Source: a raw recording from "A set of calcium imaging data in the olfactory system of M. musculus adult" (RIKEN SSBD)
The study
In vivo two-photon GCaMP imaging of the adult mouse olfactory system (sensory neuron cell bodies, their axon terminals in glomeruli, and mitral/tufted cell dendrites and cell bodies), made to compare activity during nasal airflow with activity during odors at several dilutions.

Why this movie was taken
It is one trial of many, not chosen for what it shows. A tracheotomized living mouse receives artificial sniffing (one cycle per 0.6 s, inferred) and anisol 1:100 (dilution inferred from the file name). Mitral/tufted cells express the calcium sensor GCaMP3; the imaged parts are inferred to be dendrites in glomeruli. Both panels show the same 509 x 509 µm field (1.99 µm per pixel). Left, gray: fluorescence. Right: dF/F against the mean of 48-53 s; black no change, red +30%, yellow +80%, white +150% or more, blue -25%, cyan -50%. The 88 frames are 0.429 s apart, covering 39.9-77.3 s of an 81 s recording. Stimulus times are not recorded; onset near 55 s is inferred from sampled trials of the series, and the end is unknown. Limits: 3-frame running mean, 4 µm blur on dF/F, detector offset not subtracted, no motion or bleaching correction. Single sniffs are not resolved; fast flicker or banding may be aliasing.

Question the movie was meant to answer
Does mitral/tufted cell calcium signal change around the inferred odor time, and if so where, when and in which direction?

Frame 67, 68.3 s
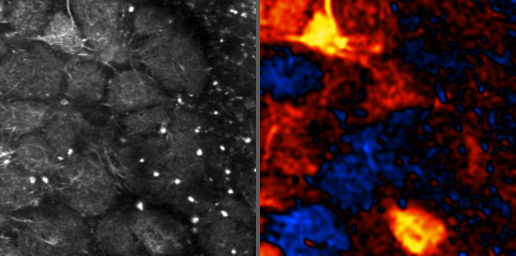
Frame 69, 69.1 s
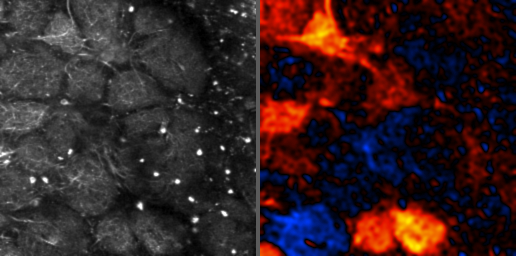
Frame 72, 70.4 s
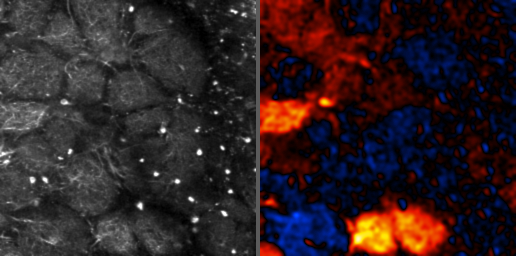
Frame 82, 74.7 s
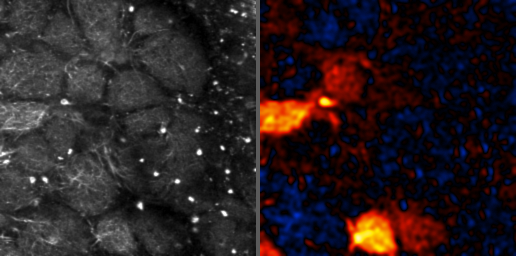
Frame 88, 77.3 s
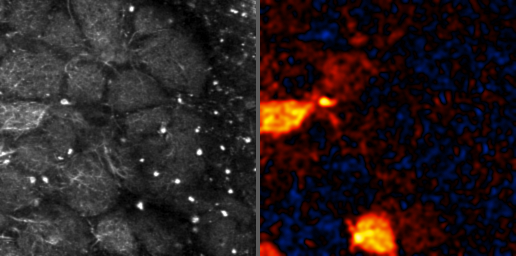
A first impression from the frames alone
One strong responder switches off with the others, then re-ignites and stays active for at least 8 s. Seen: this glomerulus drops from about 75% to just under 20% by 68.3 s, then turns upward to about 45% at 70.4 s and near 60% later, still about 50-60% at 77.3 s. The upper-edge strong glomerulus, matched in odor response, shows no second rise. Known: GCaMP3 decay only lowers the signal, so a new rise needs new calcium entry. Inference: lingering odorant, a true off-response in its axons, or self-sustained local excitation. Lingering odor alone does not easily explain a dip followed by recovery.

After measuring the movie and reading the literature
Odor-driven glomerulus dips at offset, then re-activates
When a smell apparently ended, one of seven steadily excited areas in a mouse's olfactory bulb went nearly quiet for about two seconds and then became active again for at least eight seconds, in both of two recordings of the same field.

The cause of this event could not be tested: there is no odor trace, axon-terminal recording, airflow stop or blank trial. What can be seen is clear, but it concerns one area in one field.

Of 16 glomerulus-sized areas that I boxed, seven stayed excited until the odor apparently ended, in both trials. Six of them did not pause and restart. One, at the left edge, did, in two of two trials. Its mitral/tufted dendritic calcium fell from 105% to 26% above baseline at 68.25 s, then climbed to a mean of 73% and was still high when the excerpt ended at 77.3 s. In the second trial the values were 98, 21 and 75%. The same measure in baseline windows never rose by more than 5 points; the real rises were 47 and 54. Even against the larger late fluctuations, they are 5 and 8 SDs.

Processing is not a likely source. A three-frame running mean would make a dip shallower, not create twenty frames of later activity. The gray and color panels agree, image shift is below half a pixel and saturation about 1%. A single plane cannot exclude overlapping dendrites of another glomerulus.

The pause begins when other areas switch off, and the restart comes 0.2-0.4 s after that of a lower-edge area that was suppressed late in the odor. Adding one neighbor's decay to that rebound describes the course well in one trial and moderately in the other (R2 0.94, 0.78), better than decay with a constant (at best 0.43, 0.26). But another area fits nearly as well, and the lower-edge rebound starts before the target's minimum. The sum is a description, not a mechanism.

Release from inhibition is a reasonable inference. Residual odor is about as plausible: sensitive mitral/tufted glomeruli can lose activity at high concentration, and a neighbor undershoots after offset. The first reader was right that new calcium is needed and that this area stands out, but too quick to set lingering odor aside. Axonal rebound and self-sustained activity also remain open; a second odor pulse is unlikely.

The nearest paper opened, PMC13066794, already shows mitral/tufted glomeruli active for seconds after a monitored odor offset and stresses nearly exclusive ON and OFF groups. What is left is a single reproducible ON-pause-ON area. Two unread papers, the source and Patterson 2013, may contain it. I call it a solid new case of a known kind.

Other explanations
1. Residual odor with a brief network trough: not excluded, about 50%. For: bottom-left area undershoots to -18% and -16% after offset; sensitive mitral/tufted glomeruli are often non-monotonic with concentration. Against: the late signal is roughly flat rather than clearly falling as odor clears. The first reader's statement that lingering odor cannot easily explain a dip holds only for a monotonic readout.
2. Second odor pulse near 69 s: about 4%. Against: the other 4 strong ON areas named Up, LL, Tri and D do not re-rise, though a weak pulse seen only by sensitive glomeruli is possible.
3. Sensory-axon rebound or delayed odor input: about 15%, untestable with this label.
4. Self-sustained local excitation: about 15%; explains persistence, not the delayed restart alone.
5. Processing, motion, bleaching or saturation: under 2%. A 3-frame running mean can smooth and shallow a dip but cannot create a later rise lasting 20 frames. The dF/F baseline (48-53 s) is fixed and cannot make a dip; the gray panel shows it independently. The excerpt ends at 77.3 s, so 'at least 8 s' is a lower bound and the end is unknown. A single optical plane cannot exclude overlying dendrites.
6. Separate ON and OFF cell groups within the area: no coarse segregation in 15 tiles, intermingled dendrites not separable; the imperfect map correlation (0.79, 0.75) is compatible with it.

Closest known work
Nearest: PMC13066794 (opened; iScience 2026), two-photon imaging of mouse mitral/tufted dendrites in glomeruli. Same: excitation after odor offset lasting seconds, with odor timing checked by PID; release of inhibition proposed. Differs: GCaMP6f, other odors, and ON and OFF ensembles described as nearly mutually exclusive and anticorrelated. Left as new: one reproducible ON-pause-ON area with a timed pause. Even that is softened, because its discussion mentions a transition from ON excitation to OFF activation. In this field ON and late levels are about uncorrelated (r -0.12 and -0.11 over 16 areas), too few areas to contradict the paper.
PMC3578271 (opened): OFF in 3% of responding juxtaglomerular cells, 2% of glomerular regions; cell OFF responses transient.
PMC6397952 (opened): mitral/tufted cells responding to concentration decrements; spikes.
PMC11908152 (opened): non-monotonic concentration responses in mitral/tufted glomeruli; no offset course in the passages read.
PMC8059884 (opened): varied glutamate input to mitral/tufted dendrites, including prolonged responses; no dip-then-rise in the passages read.
PMC5719977 and PMC4672005, opened: no match in the passages read.
Patterson, Lagier and Carleton 2013 PNAS (odor afterimage), cited in a check: not open, not read; it may already contain such a time course.

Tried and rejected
Artefact checks and duplicate-trial check: neither explains the rise. My first claim that several areas dip and rise was too wide: a count of 16 areas leaves 1 ON-dip-ON area. The statement that decay alone does far worse than a constant came from a model without an intercept; with one, R2 is 0.20-0.43. The two-component fit is poorer for the bright spot (R2 0.45-0.82) and, in the left upper area, misses the dip and gives almost no rebound term. Coarse segregation within the target: not found.

